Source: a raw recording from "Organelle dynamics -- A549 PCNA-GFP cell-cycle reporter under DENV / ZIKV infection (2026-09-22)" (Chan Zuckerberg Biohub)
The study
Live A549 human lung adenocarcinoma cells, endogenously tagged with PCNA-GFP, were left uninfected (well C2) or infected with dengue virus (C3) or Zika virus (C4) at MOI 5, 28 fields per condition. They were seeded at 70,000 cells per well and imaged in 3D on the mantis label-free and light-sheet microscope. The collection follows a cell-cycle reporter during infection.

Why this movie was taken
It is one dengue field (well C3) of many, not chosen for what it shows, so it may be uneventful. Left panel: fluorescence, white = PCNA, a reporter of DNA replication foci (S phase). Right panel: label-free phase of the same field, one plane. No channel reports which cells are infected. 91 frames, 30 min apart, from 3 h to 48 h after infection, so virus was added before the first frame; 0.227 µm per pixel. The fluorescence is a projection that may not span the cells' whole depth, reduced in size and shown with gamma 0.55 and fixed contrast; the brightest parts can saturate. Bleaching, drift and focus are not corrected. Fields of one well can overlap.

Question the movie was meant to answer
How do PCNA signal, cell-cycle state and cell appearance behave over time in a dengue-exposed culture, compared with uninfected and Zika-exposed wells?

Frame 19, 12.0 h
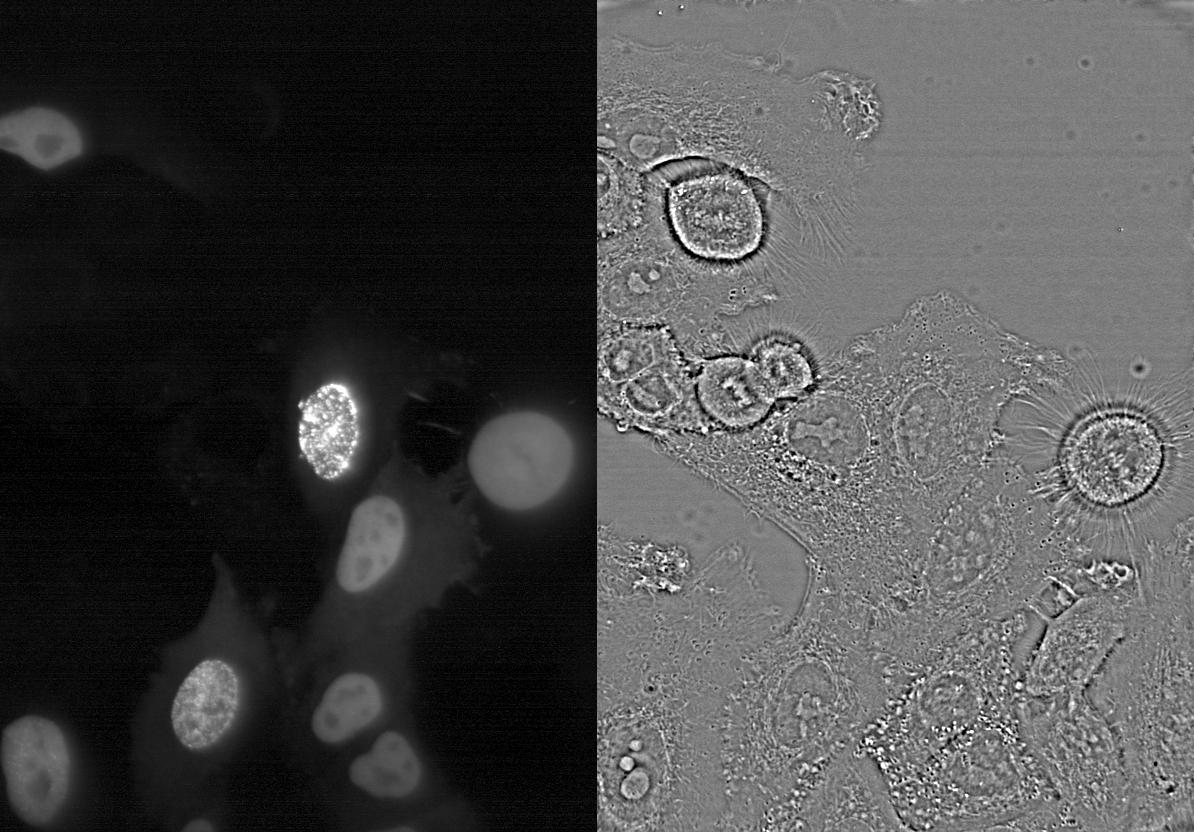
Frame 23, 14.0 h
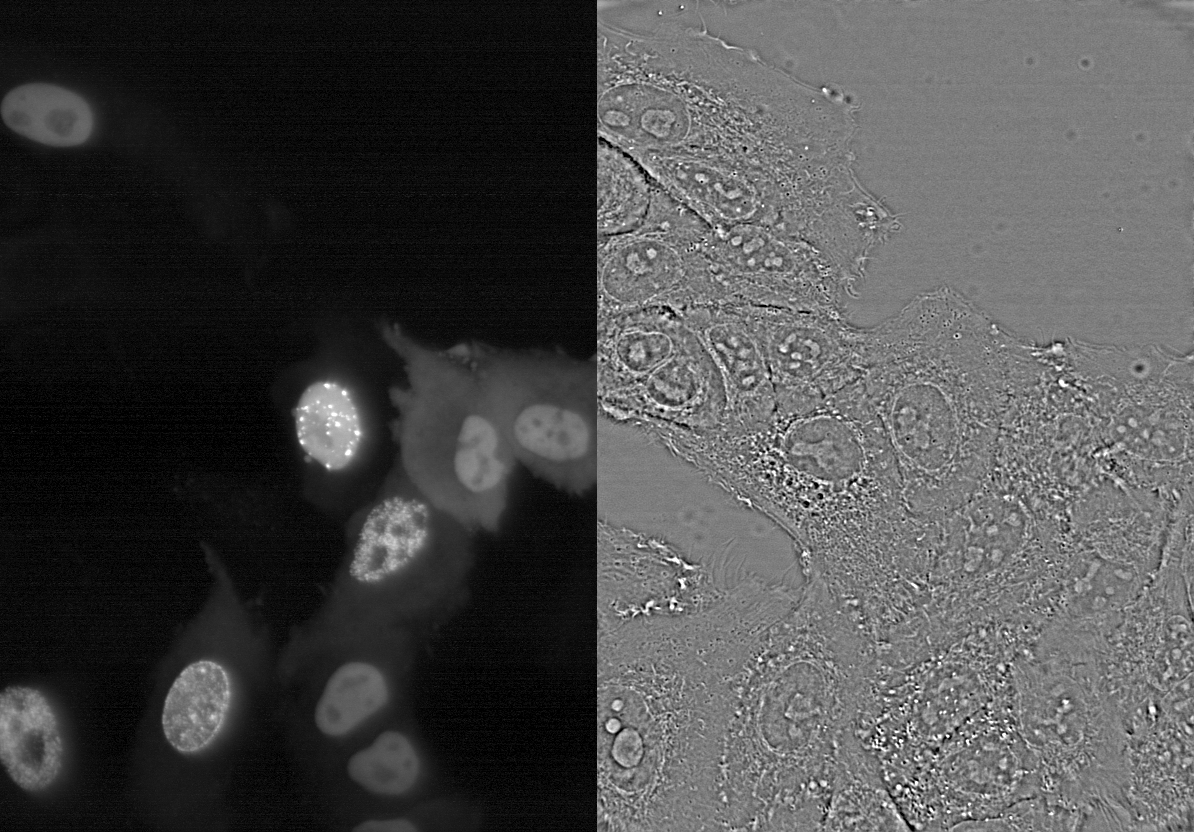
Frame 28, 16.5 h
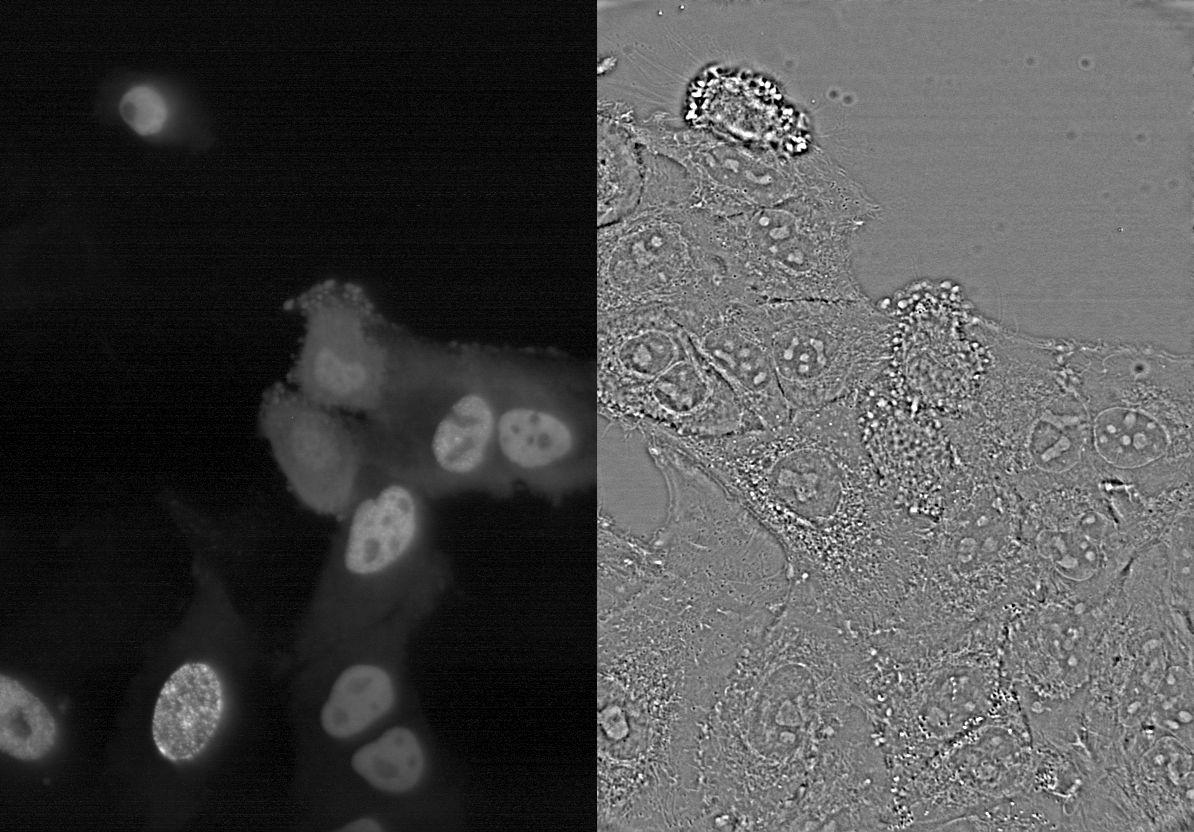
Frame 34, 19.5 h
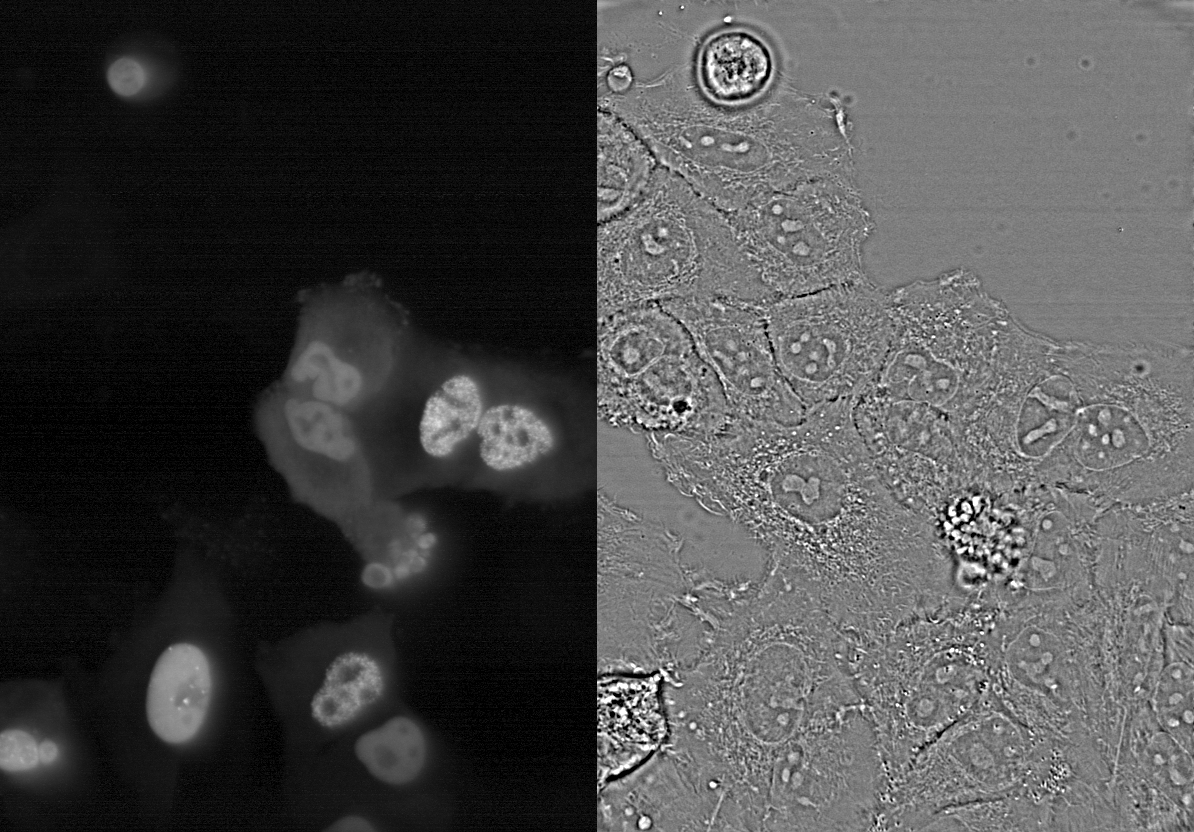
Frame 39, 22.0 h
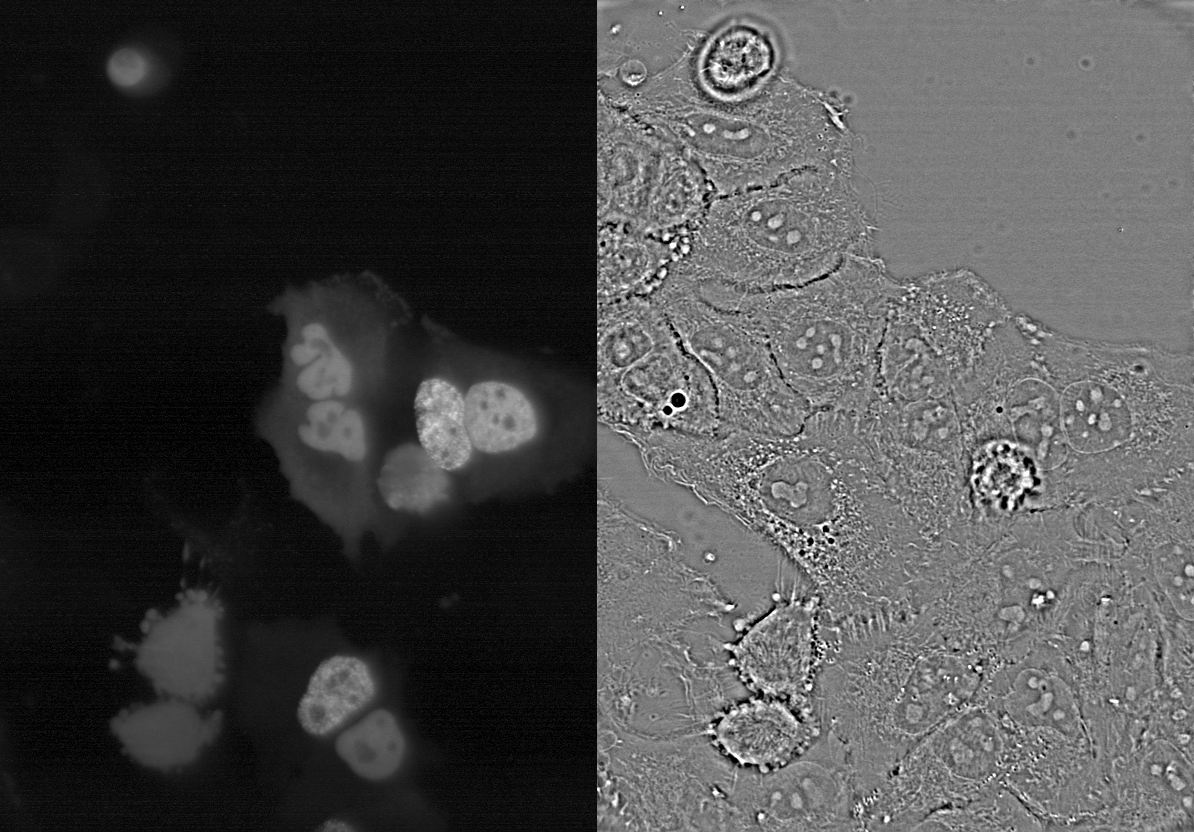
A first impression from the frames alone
Replication foci vanish mid-S for about 1.5 h, return, and the cell then fragments. Frames show crisp foci at 13-14.5 h, an almost smooth nucleus from about 16 to 17 h, foci again at 17.5-18 h and apoptotic blebs by 19.5 h. The lower-left nucleus stays sharply focal at the same times, so field-wide defocus does not explain it. Inference: clamps were unloaded and reloaded, as in a checkpoint-like pause, or foci briefly became too fine to resolve. It resembles the right-hand sisters' behaviour on a shorter scale, so intermittent replication may precede death here.

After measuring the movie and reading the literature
DNA-copying spots fade and return in dengue-exposed cells
In a dengue-exposed culture, 4 of 9 lung cells followed from the start of DNA copying nearly lost the bright spots that mark it within 7 hours, against 0 of 12 uninfected cells; in the cell described here the spots came back before it died, and the cause is untested.

What cannot be tested here comes first: there are no z planes, infection marker, direct measure of DNA synthesis or inhibitors. Infection and mechanism are therefore inferences.

PCNA forms foci where DNA is copied. In one dengue-exposed A549 cell foci appeared at 13 h, were almost gone from 16 to 17 h, returned at 17.5-18.5 h, and the nucleus collapsed at 19 h. Texture was 0.022 in G1, 0.116 at entry, 0.036 for three frames, then 0.062. Nuclear PCNA fell only about 13%, so most left the foci without leaving the nucleus.

Could the projection have made this? Possibly. It may not span the nucleus, and reduced resolution can hide fine foci. Blurring earlier frames to match widens the nuclear edge to 5.6-6.0 pixels, against 5.0 observed, and blur leaves more nucleolar contrast than was seen. But blurring the later frame 32 does reproduce the edge. Neighbouring nuclei stayed sharp in the same frames. I think defocus unlikely, not excluded.

Uninfected cells also soften after entry, but 0 of 12 fell below 30% of the entry rise. Four of nine dengue-exposed entries fell below 15%. This is weaker than it looks: two are sisters, three are in the movie picked for this finding, the threshold is post hoc, and three uninfected cells were followed only 4-5.5 h. The second dengue field alone gives 1 of 3. That cell repeats the story: entry 15.5 h, loss 20-21.5 h, brief weak return at 22 h, death about 25 h. Five of nine dengue entries had no deep loss, and five of six Zika entries had none, so nothing is claimed for Zika.

The link to death is not consistent. Three dengue-exposed cells collapsed 3-5 h after a dip began. A right-hand sister stayed dim for about ten hours, regained foci and was alive at 48 h; another daughter dipped for about an hour and survived.

The best explanation is a transient fall in loaded PCNA, so probably in DNA synthesis, in stressed cells. Hydroxyurea does this within minutes (PMC11765805), the nearest known result; what is new is a dip without a drug in a few dengue-exposed cells. Translation shut-off (PMC5225315) and RNase L (PMC8177694) are candidate causes. A checkpoint is untested; Zika-infected progenitors showed no ATR activation above mock (PMC9093132).

The record has no paper and ten searches found no live report of this in dengue infection. Next: score all 84 fields blind, check z stacks, pulse EdU during a dip, and stain for viral protein afterwards.

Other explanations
1. Defocus, or the nucleus leaving the projected depth (0.1). For: blurring f32 reproduces the observed edge width; the projection may not span the cell; z planes unavailable. Against: blurring f22-f25 does not reproduce it; nucleolar contrast falls more than blur gives; nearby nuclei stay sharp.
2. An exaggerated version of the normal early-S to mid-S softening, with foci too fine to resolve (0.2). For: uninfected nuclei fade for 1.5-6.5 h after entry, and one gave a single mid-S reading of 0.044; residual texture (0.036) stays above G1 (0.022). Against: 0 of 12 uninfected fell below 30% of the rise.
3. Pre-death failure (0.3 for this cell, overlapping the main explanation). For: the index cell, 0171 #6 and border cell #6 collapsed about 3-5 h after the dip began; Zika #9 died soon after entry. Against: foci returned first in the index cell and weakly in 0171 #6 and #6; #9 and #12 were alive at 48 h.
4. Well, phototoxicity or selection effect behind the group difference (0.35). One well per condition and this movie was picked for its dip. Uninfected wells had the same imaging schedule and no deep dips.
5. Checkpoint pause (0.15). No reporter or inhibitor; Zika-infected neural progenitors showed no ATR/ATM/Chk1 activation above mock (PMC9093132), mild evidence against.

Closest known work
Nearest: PMC11765805 (opened, passages). Live PCNA in HeLa, PC3 and DU145; hydroxyurea removes PCNA foci within minutes and they return on restart. Same: reversible dissolution of S-phase foci. Differs: drug, no virus. What is left as new: such a dip without a drug, in a few dengue-exposed cells.
PMC5225315 (opened, passages): dengue and Zika repress host translation, in Huh7 at 18-36 h and dengue also in A549. Differs: no DNA replication readout in the passages read.
PMC8177694 (opened, passages): dengue in A549 activates RNase L in some cells, with host mRNA decay and export block. Differs: no S-phase readout in the passages read.
PMC9093132 (opened, passages): Zika in neural progenitors, DNA damage and mitotic catastrophe without ATR/ATM/Chk1 activation. Differs: cell type, mitosis rather than S-phase foci. It cites Hammack et al. 2019, not found and not read; from memory it reports S-phase perturbation by Zika, a lead that could reduce the novelty.
PMC9606669 (opened, passages): DNA-PKcs restricts Zika in A549; the passages returned held nothing on S phase or PCNA.
PMC4725372, PMC4448323 (abstracts only): normal PCNA dynamics and S-phase patterns.

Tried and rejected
Defocus by synthetic blur: unlikely, not rejected, since f22-f25 argue against it but f32 is compatible. Field-wide focus or illumination change: rejected by neighbouring nuclei. Saturation, repeated frames: none. Shared cells between fields: patch correlation with main at most 0.25 against 1.0 for itself, so no overlap detected; one frame, coarse test that could miss a small overlap. 'A dip always precedes death': rejected by #9 and #12. 'Every dengue S phase is affected': rejected (#3/#8, #4/#14, 0171 #1). Zika #9 as a pause: not accepted. #9's second fall at 41 h may be the end of S rather than a second stall. Tracks break at divisions, contacts and borders; the #12 re-track misses f52 and its area fluctuates from 1662 to 3302 px. Further blur tests from f30-31 were not run: the call budget is used. Two other dataset folders on disk were not opened or used.

